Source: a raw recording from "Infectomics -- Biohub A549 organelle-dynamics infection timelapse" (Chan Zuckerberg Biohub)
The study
Live human lung adenocarcinoma A549 cells carrying fluorescent organelle reporters are imaged over time on Mantis, a combined label-free and light-sheet microscope, either uninfected or infected with Zika or dengue virus. The collection is meant to follow organelle dynamics during infection.

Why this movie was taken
It is one of 12 dengue fields (MOI 5; wells B2, C4) filmed with this marker, alongside 12 uninfected fields (wells B1, B4). It was not selected for what it shows. Top panel: SEC61B, endoplasmic reticulum (green), an archive projection that may not span the full cell depth, shown with gamma 0.7 and fixed contrast; the brightest parts can saturate. A viral sensor (magenta) is listed, but this well shows only background there, so no channel reports which cells are infected. Bottom panel: label-free phase of the same field, one plane. 50 frames, 26.6 min apart, from 3.5 to 25.24 h after infection (taking the archive's time as the first frame); virus addition is not filmed. 0.182 µm per pixel. No correction for bleaching, drift or focus. Fields from one well may overlap, so they are not independent replicates.

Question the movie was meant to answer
Do the ER signal, cell shape and cell behaviour change over this period in a dengue-exposed culture, and if so when and in which cells?

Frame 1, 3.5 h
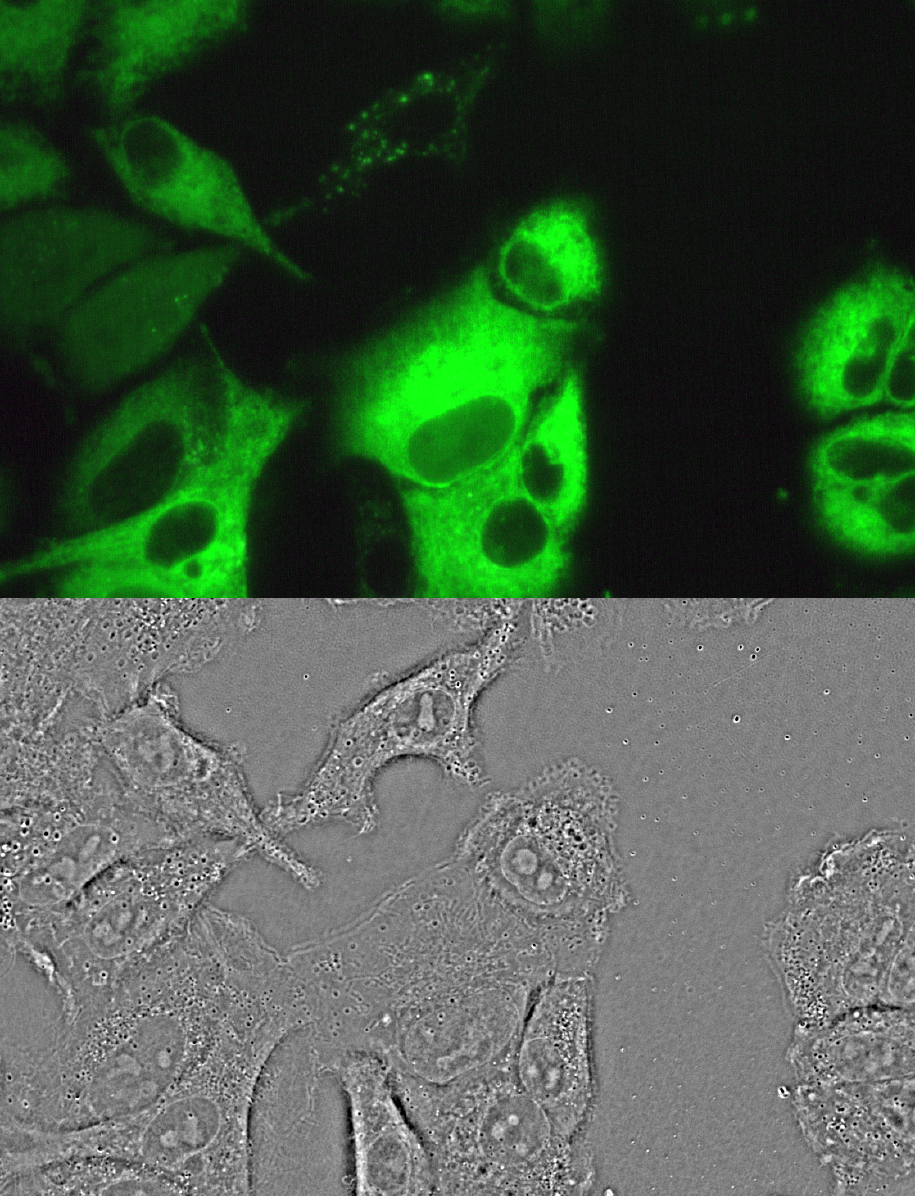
These A549 lung epithelial cells carry SEC61B, a subunit of the translocon through which new secretory and membrane proteins enter the endoplasmic reticulum. The reporter therefore marks ER membrane, which is continuous from the nuclear envelope out into the peripheral sheets and tubules. Dengue depends on this organelle: in other work, its RNA is translated at the ER, its replication complexes form in invaginated ER membrane, and new virions bud into the lumen. The experiment asks whether that use visibly remodels the ER or changes how cells look and behave.

At 3.5 h, incoming genomes have probably only begun translation, and the cells look healthy. They are well spread and attached, with intact nuclei, prominent nucleoli and thin, ruffled margins. SEC61B outlines several nuclei and is densest beside them, thinning toward the lamella of the large central cell, as expected where ER thins out. In the rounder cell above it, ER is crowded to one side of the nucleus.

Signal already varies greatly between neighbours, most likely through uneven reporter expression. One elongated cell shows mainly puncta, possibly lysosomal autofluorescence or reporter being degraded, yet phase shows an intact body. With no working infection sensor, neither brightness nor puncta identifies infected cells; each cell's own starting state is the baseline.

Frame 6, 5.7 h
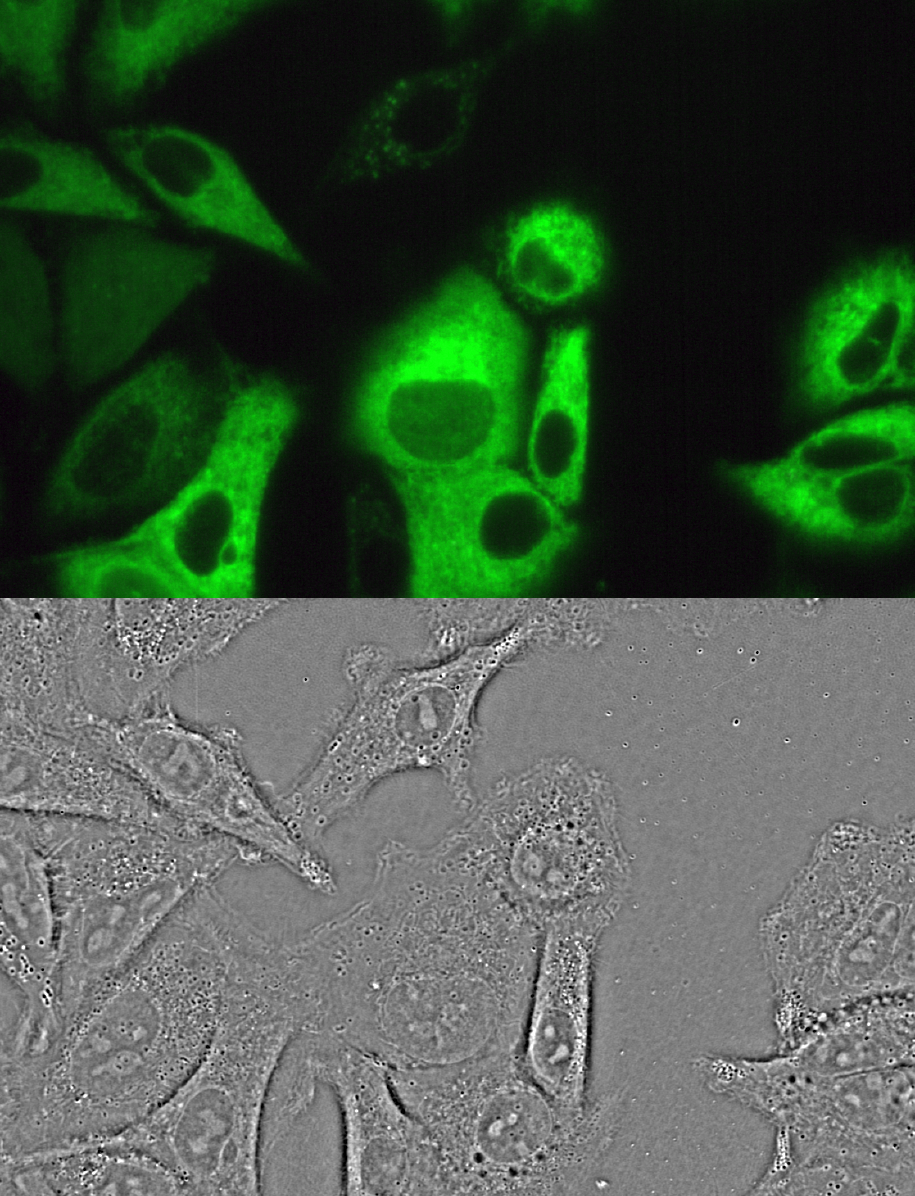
The cells are mainly moving and reshaping, and the ER travels with them; nothing yet points to viral remodelling. In the cluster across the gap, one cell pushes a pointed protrusion into open space between 4.8 and 5.3 h. SEC61B-marked ER fills its base but thins toward the ruffled tip. That fits an actin-driven leading edge that ER enters later, probably along microtubules.

Beside the large central cell, the narrow cell draws into a slim, straight-sided spindle. Its notched nucleus becomes a smooth oval, probably because forces from the cytoskeleton and crowded cytoplasm have shifted. The central cell keeps its dense ER beside the nucleus, whose facing side is now flatter.

SEC61B dims in several bright cells and in the punctate cell. Uncorrected bleaching or focus could explain this, so it is not evidence of ER loss. Phase still shows attached cells with clear nucleoli, and uninfected A549 cells also migrate this way.

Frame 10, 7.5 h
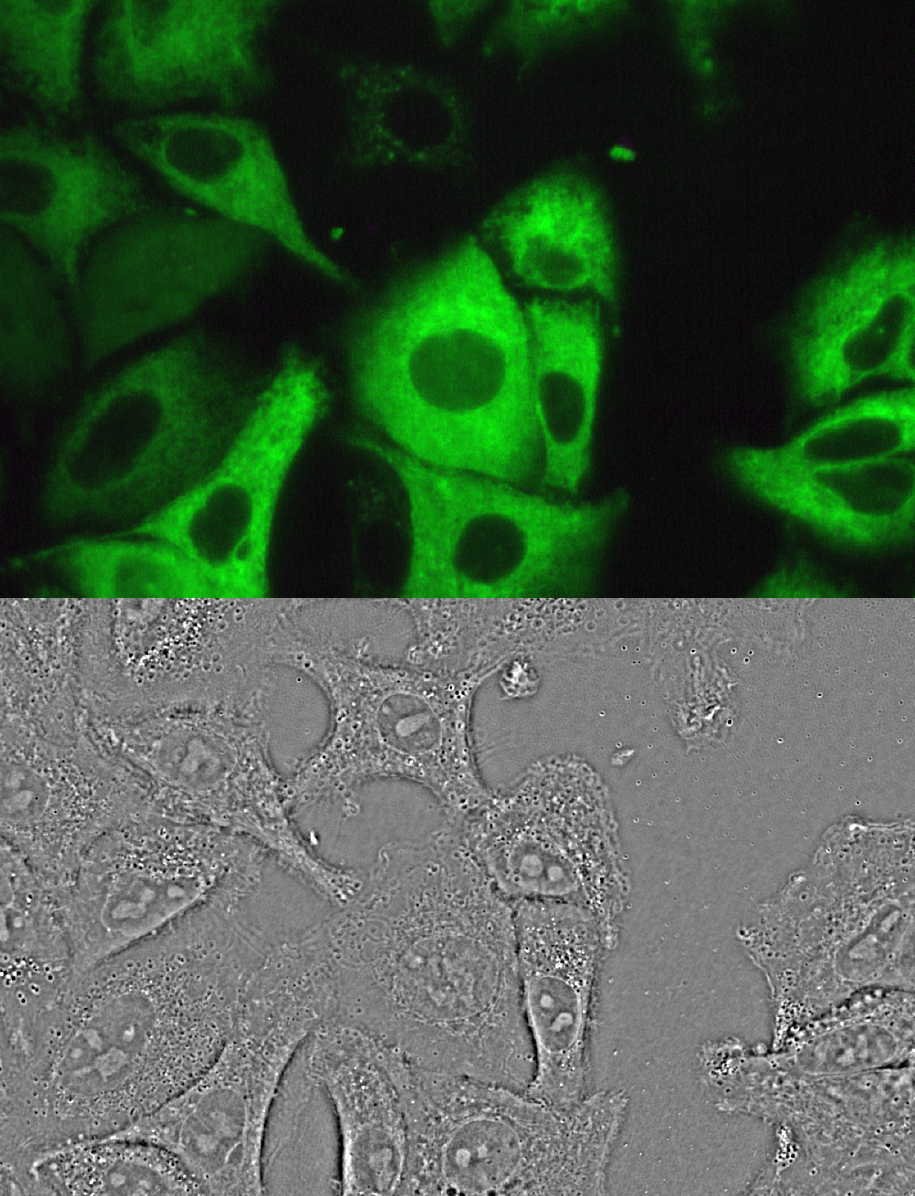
The large central cell is recentring its nucleus and evening out its ER. The nucleus moves steadily away from the lower neighbour and loses its flat side. The dense SEC61B cap persists through 7.0 h but has largely evened out by 7.5 h. Probably the nucleus and crowded organelles are being repositioned by microtubule motors and actomyosin as the cell reshapes, though a focus change could exaggerate the evening. In other work, dengue gathers ER membrane beside the nucleus, so this is not the expected viral pattern.

Neighbours rearrange too. The spindle cell broadens and fits against the cell above, so its slimming was reversible. That upper cell flattens, with its nucleus now next to the contact and ER spread toward its free edge. The lower cell extends processes to both sides. The punctate cell changes from elongated to several arms with concave edges between them, as expected for tension between adhesions, and its intact nucleus argues against death. These are ordinary motile behaviours, with no infection-specific change evident.

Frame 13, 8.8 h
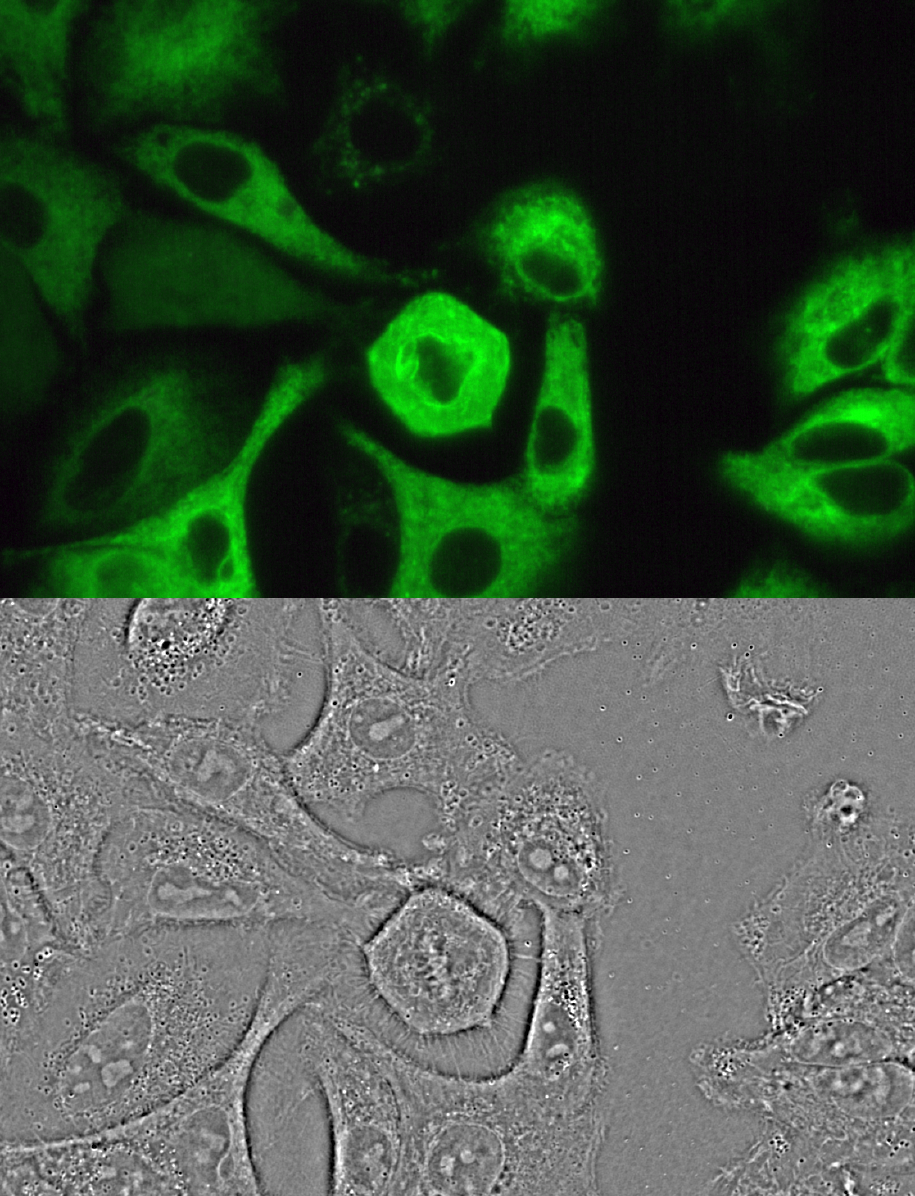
The large central cell is entering mitosis. Its nucleus keeps a smooth outline through 7.9 h, then faint SEC61B-positive folds appear across it at 8.4 h. By 8.8 h the cell has contracted to a compact polygon, and an irregular ER-poor zone edged by curved SEC61B membranes replaces the oval nucleus. Phase shows coarse clumps there and no clear nucleoli, as expected of condensed chromosomes in prometaphase after envelope breakdown. The brighter SEC61B probably reflects existing ER packed into a thicker, rounder cell rather than new synthesis.

Fine retraction fibres still tether the cell to its former footprint. In other cells, CDK1 drives adhesion loss and RhoA-dependent cortical tension during rounding, while these fibres help guide spindle orientation and respreading. The smooth, unblebbed edge argues against apoptosis, though division has yet to be seen.

The earlier recentring and even ER were therefore perhaps preparation for mitosis, not just motile reshaping. Uninfected A549 cells divide this way too, so this says nothing about whether the cell is infected.

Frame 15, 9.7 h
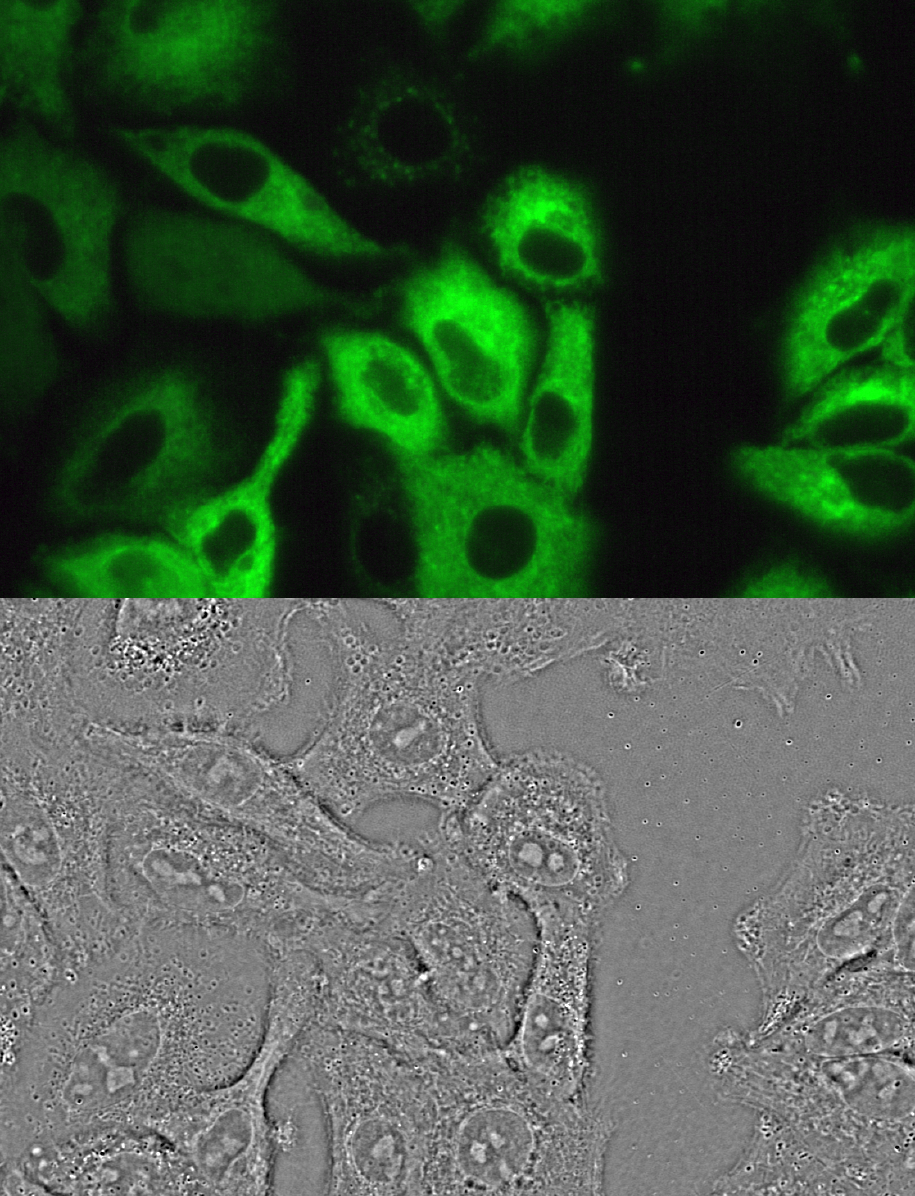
The rounded cell has completed division, confirming mitosis rather than apoptosis. Chromosome separation and furrowing fell between 8.8 and 9.3 h, when two daughters appear, each with SEC61B-marked ER around a small nucleus. Passing from prometaphase to two cells within about 27 min suggests the spindle checkpoint was satisfied without a long delay.

At 9.3 h the daughters are compact and angular, sending pointed, ER-containing processes outward, probably along the retraction fibres left by the mother. By 9.7 h they have flattened over much of her old footprint and reached their neighbours. Their nuclei have swollen into ovals with SEC61B-marked rims, and phase shows several small dense bodies, probably re-forming nucleoli. ER membrane normally supplies the new envelope, while nuclear import drives swelling as chromatin decondenses.

The lower neighbour has withdrawn its pointed process. Elsewhere, interphase cells keep their ER layout. Both daughters inherited ER, but whether they inherited virus is unknown.

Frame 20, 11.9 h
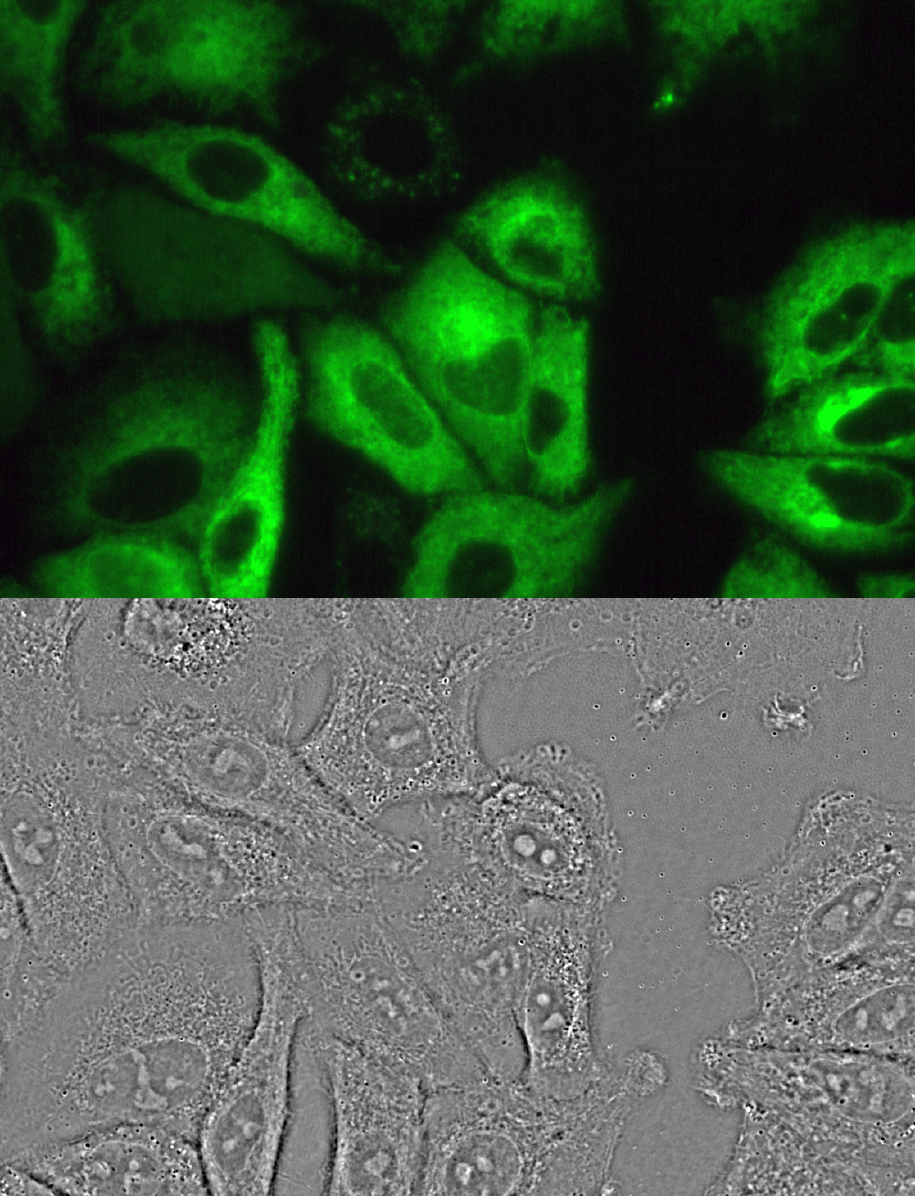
The daughters are settling into interphase with different ER layouts. Their nuclei remain smooth, with nucleoli in phase, as both cells spread and lengthen along a straight shared border. One stays oval-nucleated with fairly even ER. In the other, dense SEC61B gathers on one side from 11.5 h and, by 11.9 h, sits against a flattened, notched nucleus. Probably ER and other organelles are collecting around the centrosome and pressing on the nucleus.

Two cells across the gap also show denser ER beside their nuclei by 11.9 h. Dengue replication could produce this by now, but the mother had a similar cap at 3.5 h, and focus may add to the contrast. Persistence would strengthen a viral reading.

The spindle cell pulls into a smooth oval by 10.6 h, then respreads with its nucleus intact, so this was reversible contraction, not mitosis. The lower neighbour extends a new process into the gap, ER trailing its ruffled tip.

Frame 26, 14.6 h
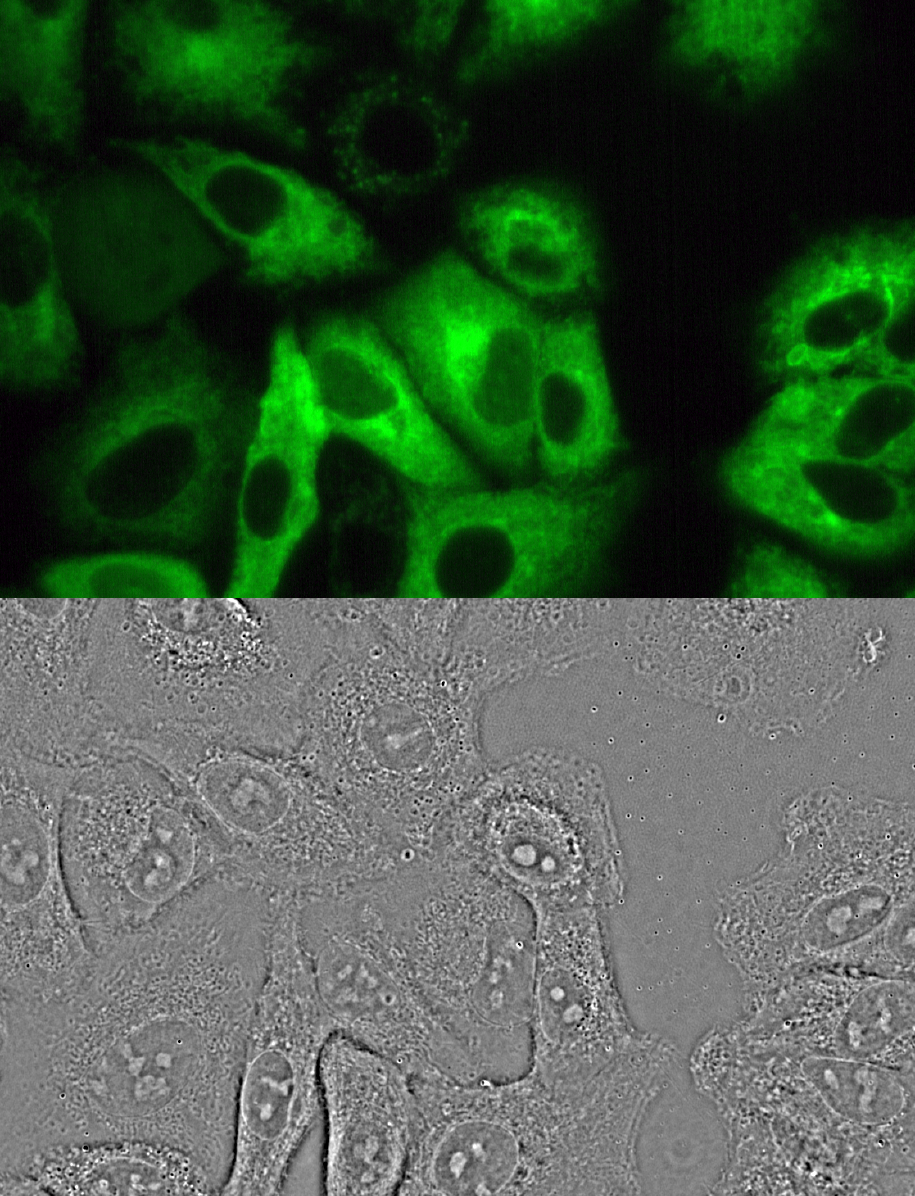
The cells keep reshaping, and their perinuclear ER is being gathered and released on different schedules. The daughter with the dense SEC61B cap has kept it since 11.5 h, its nucleus now narrow and pressed toward the spindle cell. Its sister's nucleus moves to the opposite end of that cell, with ER thickening behind it. Probably both are organising ER around a centrosome as they polarise after division.

Across the gap, the two juxtanuclear accumulations last through 14.1 h but have largely spread out by 14.6 h. Such reversibility weakens the viral reading without excluding infection, though focus may contribute.

The spindle cell draws into an oval again at 12.4–12.8 h, then respreads with its nucleus intact, consistent with repeated actomyosin contraction. The bright elongated cell again shows a small ER-rimmed body beside its nucleus at 12.8–13.7 h. It has carried this body since 3.5 h, when phase gave it a nucleus-like rim, so it is probably a nuclear lobe or micronucleus passing in and out of the imaged depth, not a new vacuole. Two upper-left neighbours retract their long tails. Nucleoli remain clear, and no cell is visibly dying.

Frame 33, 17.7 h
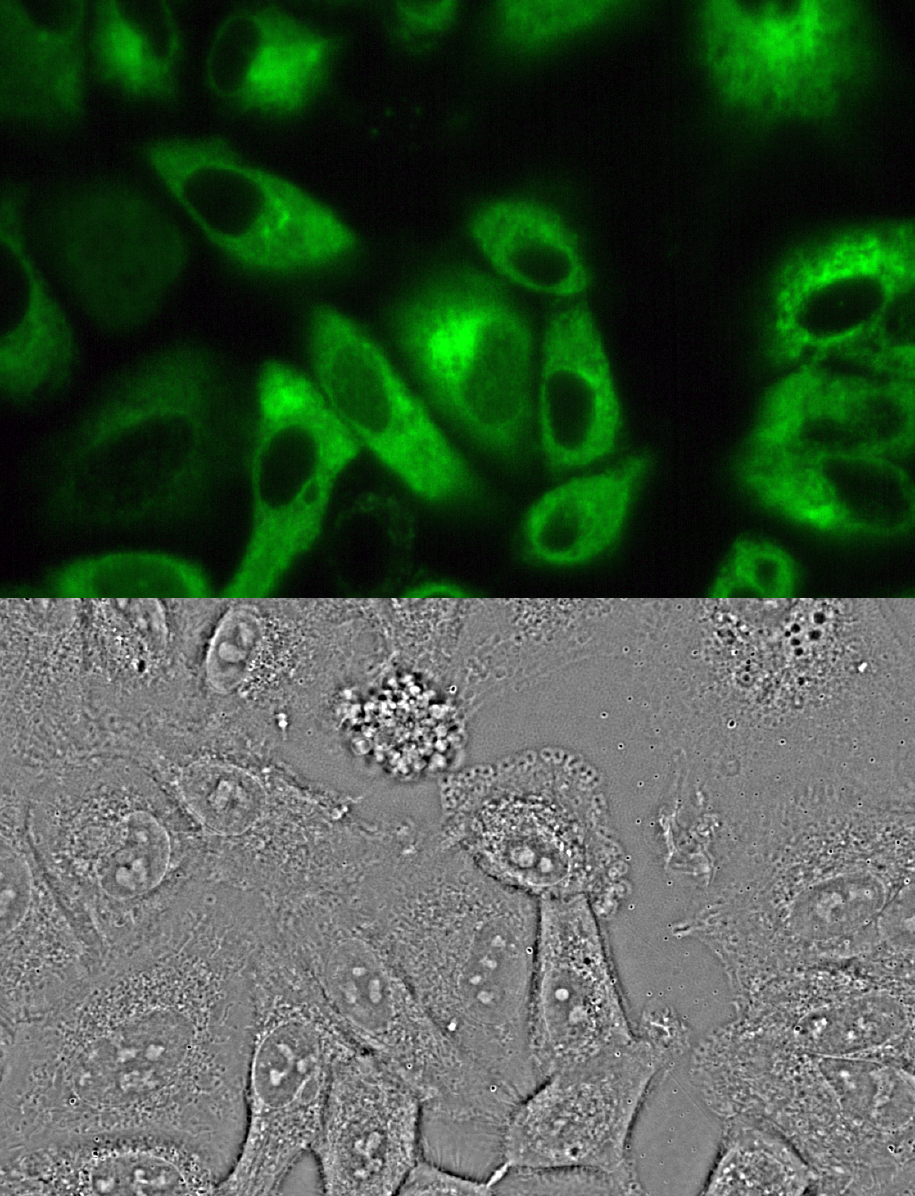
At least two cells complete division while another dies, so the culture is still cycling at nearly 18 h. At the upper left, a cell rounded at 15.9 h has become two daughters by 16.4 h, still joined by a thin bridge, and each soon has dense ER beside its nucleus. The lower neighbour is spread with a smooth nucleus through 16.4 h, contracts around an irregular ER-poor zone by 16.8 h, as in the earlier prometaphase, and has split by 17.3 h. At 17.7 h a daughter has an ER-rimmed nucleus and is respreading. Below the cluster across the gap, another cell rounds on retraction fibres at 16.8–17.3 h and a small cell with a ring-like nuclear rim replaces it by 17.7 h, probably a third division cut off by the field edge.

The punctate cell still has a nucleus and spread body at 17.3 h. By 17.7 h it has collapsed into a cluster of blebs and its SEC61B puncta are nearly gone. This abruptness suggests apoptosis, in which caspase-activated ROCK drives blebbing (PMC8087448). Dengue could be the cause, but this cell looked unusual from the start.

The first mitotic daughter's ER cap has now lasted six hours, while its sister's accumulation evens out by 17.7 h. The two cells across the gap that had spread out their dense ER by 14.6 h gather it beside their nuclei again by 17.3 h, so these cells repeat the cycle.

